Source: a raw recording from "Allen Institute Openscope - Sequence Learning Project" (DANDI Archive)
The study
Head-fixed mice on a running wheel passively watch three 2 s natural movie clips (A, B, C) while two-photon imaging covers four visual cortical areas at two depths each. Random-order sessions come before and after training on the fixed sequence A-B-C. The study asks whether neurons come to predict a learned sequence, and whether this is common to several areas.

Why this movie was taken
One of many recordings, not chosen for what it shows. Random order, no earlier training on record; mouse 690567 (male, 140 days, Cux2-CreERT2;Camk2a-tTA;Ai93), posteromedial visual cortex (PM), 275 µm deep, 43 min into the session. GCaMP6f in upper-layer excitatory neurons brightens when a cell fires. Left: fluorescence. Right: dF/F against each pixel's median in this clip, black 0% to white +70%; flickering speckle is noise. 142 frames, about 0.42 s apart, each averaging 4 raw frames, so fast events blur. 1.21 µm per pixel; smoothed, motion-corrected by the authors. Onsets (s): grey -1.2, 0.8, 6.8, 18.8, 40.8, 52.8; A 4.8, 10.8, 14.8, 24.8, 32.8, 54.8, 58.8; B 2.8, 16.8, 26.8, 28.8, 30.8, 34.8, 42.8, 48.8; C 8.8, 12.8, 20.8, 22.8, 36.8, 38.8, 44.8, 46.8, 50.8, 56.8. Running (cm/s, 3 s means from 0 s): 0 26 18 29 2 0 8 15 15 0 0 2 38 46 6 0 0 0 0 2.

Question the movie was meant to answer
Which cells change brightness, when, and does this relate to the clips, grey screen or running?

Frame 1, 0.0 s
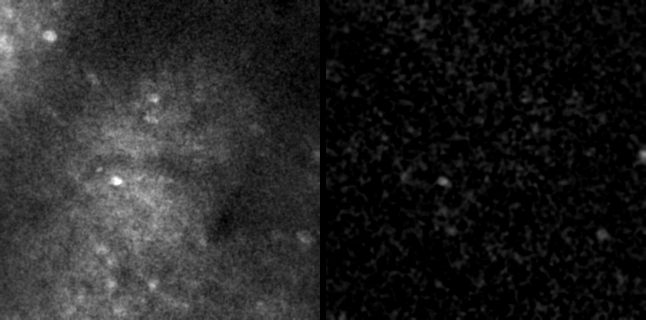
The tissue is upper-layer cortex in PM, a higher visual area, where excitatory neurons receive input from V1, other cortical areas and thalamus, along with signals about arousal and movement. When a neuron fires, calcium enters through voltage-gated channels and binds GCaMP6f. Brightness therefore reports recent spiking, rising quickly and fading over several hundred milliseconds. The compact spots are probably cell bodies, and the diffuse glow between them is probably mostly neuropil (dendrites and axons) plus out-of-focus light. The dark patches are probably shadows of overlying vessels, where activity would be harder to detect. With no recorded training on A-B-C, this session can show responses to clips, grey or running, but not yet a learned prediction.

At this moment the mouse is near rest and has faced grey for 1.2 s, and most of the population is close to its usual level. A few cells stand above their own medians: the bright cell left of centre, one at the right edge and a fainter one in the lower right. They may be firing spontaneously, responding to grey, or still fading from earlier activity; one frame cannot separate these. The bright cell at the upper left shows no matching dF/F rise, so its brightness is its usual level, perhaps from high indicator expression or sustained calcium, rather than a new burst.

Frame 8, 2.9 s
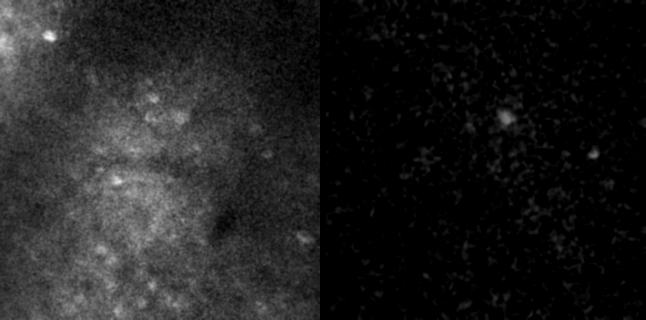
A neuron in the upper centre of the field fires a burst that no clip triggered. It is near its usual level at 0.8 s, bright by 1.7 s, and fades over about a second to a weak glow by 2.9 s. This fast rise and slow decay fits a brief burst, with the tail reflecting calcium clearance and its slow release from GCaMP6f. The screen stayed grey throughout, because the 0.8 s onset only continued the earlier grey, and the mouse was near rest on average. The burst is therefore probably internally driven, although one event cannot exclude a delayed response to grey or to preparing to run. The thin streaks beside the cell at 1.7 s may be its dendrites or slight tissue movement.

A cell farther left is also active from 0.8 to 2.1 s, while the bright cell left of centre falls back toward its median. Clip B has been on for only 0.1 s, so the small spot newly bright at the right cannot yet be assigned to it.

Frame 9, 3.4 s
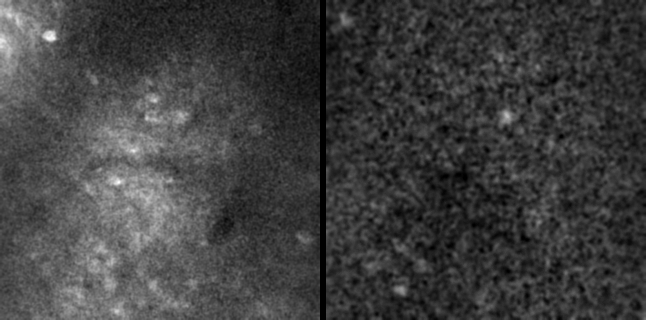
Fluorescence rises across almost the whole field, but most of the rise is probably screen light rather than a population response. It appears within one frame, 0.6 s into clip B, and adds a similar absolute amount to dim vessel-shadowed tissue and to bright tissue. Light reaching the detector would do this, whereas neural signal should scale with the labelled tissue. Clip B adds a similar uniform step in V1 of the same mouse in another recording. A smaller part does follow the labelled tissue: brighter regions gain several per cent more, probably from neuropil. Running averages 26 cm/s from 3 to 6 s, so visual drive and locomotor arousal overlap as causes of that part. In PM, running raises activity in some cells and lowers it in others, with the average link often negative during visual stimuli (PMC8967903). The resting tissue keeps its position and detail, so a depth shift is not needed.

The upper-centre neuron still stands slightly above this raised background, consistent with its fading burst. The small spot at the right has gone, so activity there was brief. A newly bright spot at lower left may be a cell responding to B or running.

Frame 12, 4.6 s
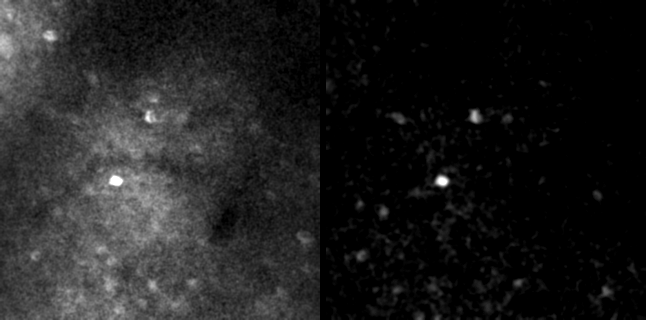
Two neurons fire late in clip B while the mouse averages 26 cm/s. The bright cell left of centre, probably the one active at the start, stays near its median through 4.2 s. By 4.6 s it reaches the top of the dF/F scale, a rise within one frame that fits a strong burst. A cell just left of the earlier upper-centre burster brightens by 4.2 s and remains active. Another neuron farther left is active from 3.8 to 4.2 s, then fades. This staggering could follow different moments of the clip, but running is an equally open cause, and only repeats of B without running could separate them.

The field-wide rise vanishes between 4.2 and 4.6 s, even in shadowed tissue, and faster than a calcium decay would suggest, again fitting screen light. The extra signal in brighter tissue outlasts it, so neuropil there probably remains more active than before the clip. The fainter lower-left spots are uncertain, as the lower background also makes them easier to see.

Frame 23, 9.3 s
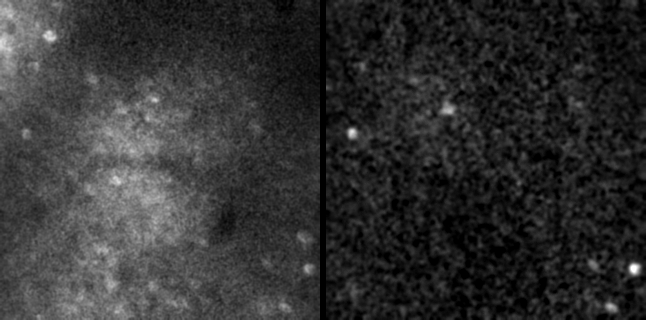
Different neurons fire one after another through clip A, rather than the population rising together. About 0.7 s into A, a cell at the upper-left edge and a small group in the upper part of the field are active. By 6.3 s the edge cell is quiet, another upper-left cell is active, and the bright cell left of centre has faded and risen again. At 6.7 s, a cell above it and the ring-shaped cell at the right edge burst strongly, then largely fade by 7.6 s in grey. This turnover could follow A's changing content, but running is still sustained and A needs repeats.

Grey does not silence the network. A left-side cell and one in the lower-right corner are active from 7.6 to 8.4 s. Another near the lower-right edge is already near the top of the scale at 8.8 s, as C starts, which is too early for C to be its likely trigger. The left-side cell is stronger by 9.3 s, so C may have boosted it. An upper cell active at 5.9 s in A is active again in C, hinting at broad tuning.

The background stays low in A, then steps up around the switch to grey and again with C, despite continued running, which strengthens the screen-light explanation.

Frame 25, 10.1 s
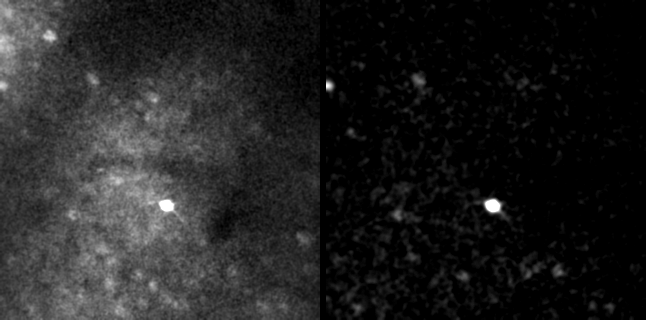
A neuron near the centre of the field, barely visible at 9.3 s, fires the strongest burst so far. It brightens by 9.7 s, 0.9 s into C, and is brighter still at 10.1 s, so its spiking probably continued across both frames. Thin processes beside it light up too, probably dendrites, which calcium can enter as action potentials travel back from the cell body. The soma looks larger because the signal saturates, not because it swells.

Other neurons take turns around it. The left-side and lower-right cells fade, an upper-left cell peaks at 9.7 s and weakens, and a left-edge cell brightens through 10.1 s. This turnover could follow C's changing content, but running averages 29 cm/s. The C at 12.8 s, with the mouse nearly still, is a useful test.

Background drops within C, even in shadowed tissue, while most cells stay recognisable. Changing screen brightness remains the likelier cause, rather than population silencing.

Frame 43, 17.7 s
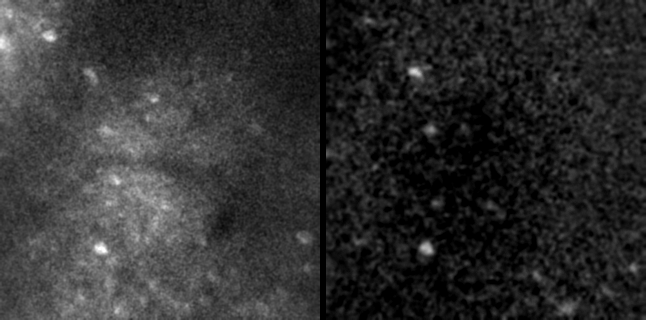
The network enters its most active spell so far just as the mouse stops running. From 13.0 to 17.2 s about 11 cells are active at once, compared with about 3 in the first nine seconds. They are spread across the field and across C, A and the start of B. Neuropil in the brighter tissue rises as well, most strongly near 14.7 s. Running averaged 29 cm/s until 12 s and at most 2 afterwards. The surge could be arousal outlasting the run, release from running-related suppression (common in PM during stimuli, PMC8967903) or a chance network event. The resting tissue looks nearly unchanged, so a depth shift is an unlikely cause.

Within this spell the near-centre neuron fires strongly again at 13.9 s, 1.1 s into C, close to the moment of its burst in the first C. It stays near its median during the A between them. A particular moment in C probably drives it, with or without running, though two repeats are few. A separate lower-left neuron brightens late in both A clips, at 12.2 and 16.4 s, hinting at a late-A response, although its second burst lasts into B. An upper-left cell stays active across A and C, so its firing is not tied to one clip.

Early in B, background rises again without running. The dF/F rise is strongest in dim tissue, as expected if screen light adds to a low baseline.

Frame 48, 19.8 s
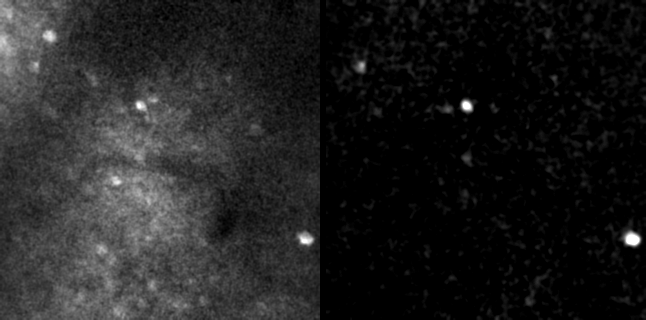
The ring-shaped neuron at the right edge fires in at least two bouts across the switch from B to grey. It brightens by 18.1 s, dims at 18.5 s, then saturates from 18.9 to 19.8 s. Faint processes extending from it at 18.1 and 19.4 s are probably dendrites. Because the first bout precedes grey, grey cannot be its only trigger. Its earlier burst also came near the end of a clip, but running is resuming (mean 8 cm/s from 18 to 21 s) and remains a possible influence.

The crowded activity of the previous seconds is thinning, and other neurons take turns. An upper-right cell is active late in B and fades in grey, a central cell flashes only at 18.9 s, and an upper-centre cell brightens from 18.9 s and is strongly active by 19.4 s.

The left-of-centre neuron stays near its median through late B instead of repeating its burst at 4.6 s, weakening a fixed late-B response. The lower-left neuron that fired late in A meanwhile fades. Background again falls late in B, at nearly the same clip time, supporting screen light. The further drop during steady grey lies mainly in the brighter central tissue, so it probably reflects neuropil settling.

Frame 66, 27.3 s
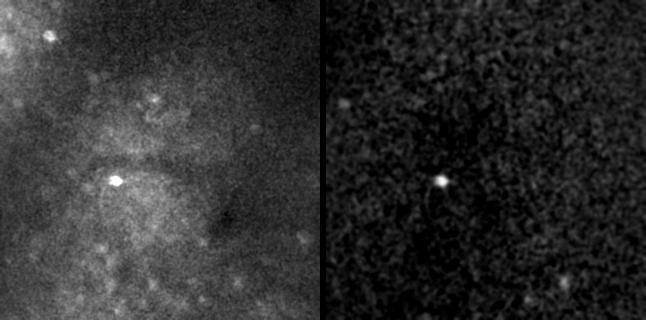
Active cells keep changing as clips change, but several span more than one stimulus. The upper-centre neuron saturates late in grey and still does 0.2 s into C, so its firing probably began without a clip; it is back at its median 1.5 s into C. The upper-left cell active in grey fades, then fires again 0.8 s into the next C, arguing against a response to grey alone.

The near-centre neuron rises at 23.6 s and bursts strongly at 24.0 s, 1.2 s into the second C, close to the clip time of its earlier bursts. It stayed silent in the C just before, so this moment of C probably raises its chance of firing without guaranteeing it. In V1, neurons likewise answer movies with brief, precisely timed but stochastic episodes of spiking (PMC8397750). A left-side cell saturates with it. Few other cells are active from about 21.9 to 25.7 s although running averages 15 cm/s, so running alone does not raise the population.

Three upper-left cells are active 1.3 s into A despite a low background. By 0.5 s into B, the bright cell left of centre bursts from its median, outlining a thin curved process, probably a dendrite. Background rises early in B for a third time, again fitting screen light.

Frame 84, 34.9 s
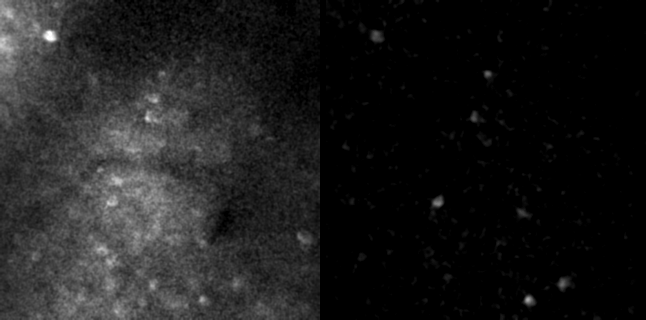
Three B presentations in a row, with the mouse nearly still, share only some of their active neurons, so neither B's content nor running alone explains who fires. The bright cell left of centre is active from 27.3 to 31.6 s, with a dip at 28.2 s. It then falls to about half by 32.0 s, so its indicator clears quickly and spiking must have continued or recurred across two clip boundaries. An upper-centre cell flashes mid-way through the second B. A cell below it brightens 0.8 s into the third, saturates, stays bright 0.9 s into A and then fades. It was near its median in the first of these Bs, although a cell at the same place fired late in B at 4.6 s. By contrast, two left-edge cells brighten modestly in every one of the three Bs, one 0.5 to 1.1 s in and the other about 1.5 s in, so B's content may drive them.

The right-edge cell bursts 0.3 s into the third B, so it needs neither grey nor running. A far-lower-left cell stays active through two Bs into A. These patterns suggest ongoing network activity is mixed with visual drive. In A, two of the upper-left cells active late in the previous A are active again 1.3 s in, hinting at a late-A response.

The upper-left bright cell rises too, alongside thin processes, so its high baseline is not fixed. At 34.9 s a separate neuron just below the left-of-centre cell is active.

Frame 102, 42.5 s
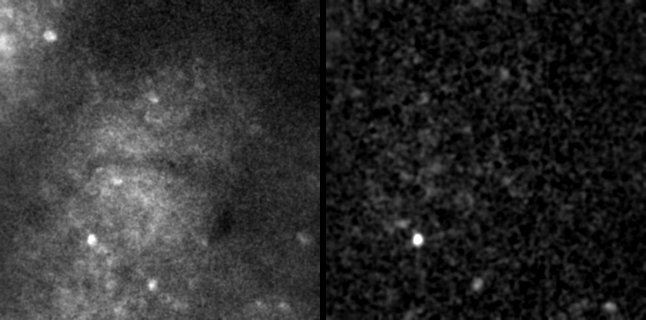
Running at its fastest so far (38 then 46 cm/s) does not light up the whole population; small groups still take turns. Activity is widespread at 36.2 s, late in B and near running onset, when neuropil in the brighter tissue also rises, and it is sparse 0.6 s into C. The near-centre neuron then bursts at 37.9 s, 1.1 s into C, the fourth burst it has fired at this moment of the clip. A left-side pair fires with it; the pair's upper cell was weakly active in B, so it is not C-only.

In the next C the pair is active again, but the near-centre neuron brightens only weakly at 40.0 s. A different neuron, well above it, saturates instead. This part of C therefore seems to favour a small group whose members vary from one repeat to the next.

These cells are near their medians 0.4 s into grey. By 42.5 s another left-side neuron bursts without a clip. A neuron at the same place also burst late in the grey that began at 18.8 s, but both periods came with changing running, so this may be spontaneous, a delayed grey response or linked to running. The background rise between the last two grey frames lies in the brighter tissue around this cell, unlike screen light, so it is probably neuropil activity.

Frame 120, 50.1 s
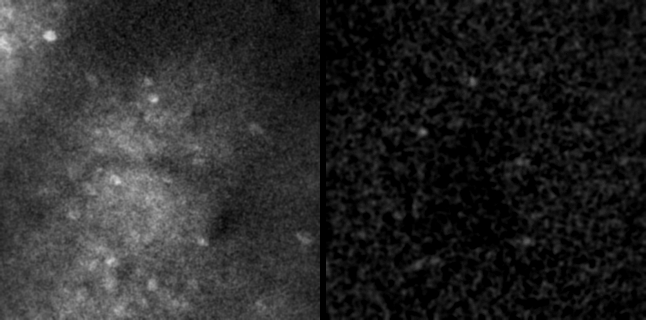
The population settles from a run of small bursts into a lull from about 46.3 s, with no more than about two cells standing out at a time, although clips continue. This is about as sparse as the spell near 22 to 26 s. The left-side neuron's burst is almost over by 43.8 s, mid-B, when two upper-centre cells, an upper-right cell and a lower-right cell are active. By 45.0 s, only 0.2 s into C, one upper-centre cell persists, two left-of-centre cells are bright, and the upper-left bright cell and a bottom cell have strengthened. The bottom cell was already active in grey and B, so no single clip drives it. One of the left-of-centre cells, just above the dark band, fires weakly again 0.3 s into the next C, hinting at an early-C response.

Most of these cells fade by 46.3 s and are near their medians by 47.5 s, when background is higher again, so low background alone does not hide them. The mouse has stopped running, and lower arousal may contribute. However, the earlier lull came while the mouse ran and the most crowded spell came while it was nearly still. Adaptation to the repeated C is also possible.

The near-centre neuron stays close to its median through both Cs, so its response to C is not obligatory. Background is low late in both Cs, then rises in B mainly over dimmer tissue, again fitting screen light.

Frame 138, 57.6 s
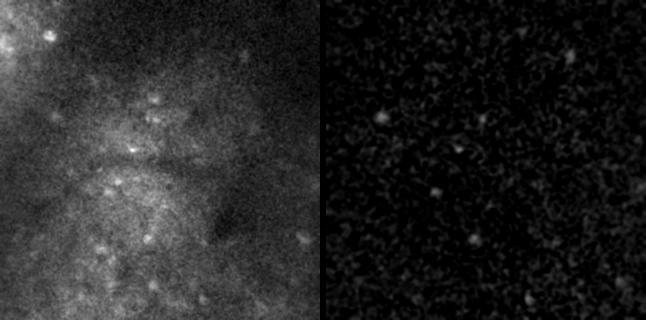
The population stays sparse until about 55 s, then recovers during A while the mouse remains still, so lower arousal from stopping cannot by itself explain the lull. One neuron just above the dark band left of centre is the exception. It begins to brighten as C starts, bursts by 0.5 s into the clip and is near its median by late C. It bursts again 0.4 s into the next C, about as strongly. A neuron at the same place also fired early in the two preceding Cs, so early C content probably drives it. The near-centre neuron does not fire in the first of these Cs, including at its usual moment.

Grey recruits only faint cells. At 0.3 s into A, one lower and one upper neuron are active, then by 1.6 s a different group replaces them, including several upper-left cells. The brightest of these matches one that fired late in the As from 24.8 and 32.8 s, supporting a late-A response, although it also fired once in B. An upper-centre neuron bursts 1.2 s into A, dims, and fires again 0.4 s into C alongside others, so it is not tied to one clip.

Background falls late in both C and A despite these active cells, again fitting screen light rather than silencing.

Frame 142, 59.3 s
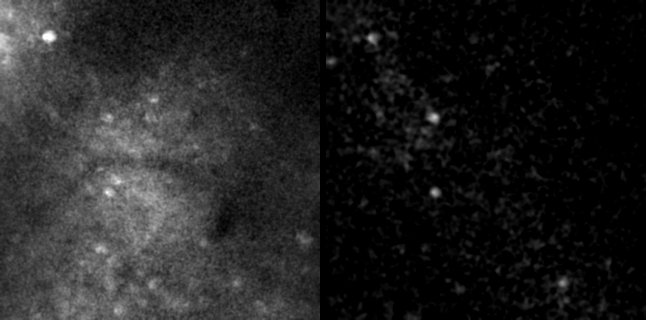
A left-of-centre neuron, probably the lower of the two neighbours separated earlier, fires a clear burst 1.3 s into C. Already weakly active at 57.6 s, it brightens sharply at 58.1 s, dims by 58.5 s and then changes little to 59.3 s. Other bursts in this field lose about half their signal within a frame, so it is probably still firing as A begins rather than only clearing calcium. The near-centre neuron does not burst at 58.1 s. It has burst strongly in four of the ten Cs, each time peaking 1.1 to 1.3 s in, and at no other time, so it is probably biased towards C but unreliable.

Late in C, other neurons join: a bottom cell peaks at 58.5 s, with a far-left cell and a neighbour of the bright upper-left cell. The neighbour strengthens through 58.9 s, 0.1 s into A. By 59.3 s these are inconspicuous, while the bright cell itself, an upper-left cell and a lower-right cell are active. Early A may recruit them, although the neighbour's abrupt loss could include a focus shift.

Running averages only 2 cm/s, so sustained running is unnecessary for this turnover. Across the recording, clips probably time the firing of a few cells without fixing it, and behavioural state may shape which of them respond. One minute shows nothing about learned prediction.

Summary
Upper-layer excitatory neurons in PM combine visual input with ongoing network activity and behavioural state. Their spikes admit calcium, which GCaMP6f reports as a fast rise and slower fade. For most of the minute, a few neurons fired at a time and the active set kept changing. An upper-centre neuron burst in grey at 1.7 s, and the left-of-centre neuron burst late in B at 4.6 s. A near-centre neuron burst late in C at 10.1, 13.9, 24.0 and 37.9 s, but not in the other six Cs. Just after running stopped, about 11 cells were active at once from 13.0 to 17.2 s, the most crowded spell. The right-edge neuron fired at 6.7 s, from 18.1 to 19.8 s and at 31.1 s, in differing contexts. Three consecutive Bs (26.8 to 32.8 s) shared only some cells, and the fastest running (36 to 42 s) produced no population-wide burst. Activity was sparse near 22 to 26 s with running and from 46.3 to 55 s without it. The uniform background steps were almost certainly screen light, since they repeat with each clip and appear in V1 of the same mouse; smaller rises confined to bright tissue (3.4, 14.7, 36.2, 42.5 s) were probably neuropil.

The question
Partly answered. Which cells brighten, and when, is clear for strong bursts. The best clip candidate is the near-centre neuron: four bursts, all peaking 1.1 to 1.3 s into C, with and without running, and none at any other time. It failed in six Cs (one weak rise at 40.0 s), so it is C-biased but unreliable. A cell above the dark band fired 0.1 to 0.5 s into C at 13.0, 45.0, 47.1, 51.3 and 57.2 s, but also late in A at 6.7 s. An upper-left cell fired late in A at 26.1, 34.1 and 56.4 s, but also in B. Bursts in grey (1.7, 20.2, 42.5 s) show that a clip need not be on screen, but do not establish a grey response. The number of active cells did not rise with running speed, and the peak followed a stop. Learned prediction cannot be tested here.

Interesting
1. Responses to C may depend on behavioural state. The early-C cell above the dark band fired in all five Cs with the mouse nearly still and in none of the five with running. A left-side cell that fired late in C showed the reverse, at 24.0, 38.3 and 40.0 s and weakly in the other two running Cs. Low confidence: the cells were picked after looking, and running and stillness fall in different parts of the minute. Test all cells over the whole session, with pupil size.

2. About 11 cells were active at once at 13.0 to 17.2 s, just after a run ended. This may be arousal outlasting the run or release from suppression; in PM, running often goes with lower activity during stimuli (PMC8967903). Moderately sure of the surge, low confidence in its cause. Average activity around every running stop in the session.

3. The left-of-centre neuron stayed active from 27.3 to 31.6 s across B repeats, then lost about half its signal within one frame. This may be sustained or recurrent firing that carries activity between clips. Moderately sure. Infer spikes at full frame rate and compare many B-B pairs with single Bs.

4. Thin processes brightened beside bursting cells (9.7, 19.4, 27.3 s). They are probably dendrites carrying back-propagating action potentials, though local dendritic events are possible. Moderately sure, since movement can also create streaks. Fast, higher-magnification imaging, with sparse labelling to trace each process to its soma, would show whether dendritic signals occur without somatic ones.

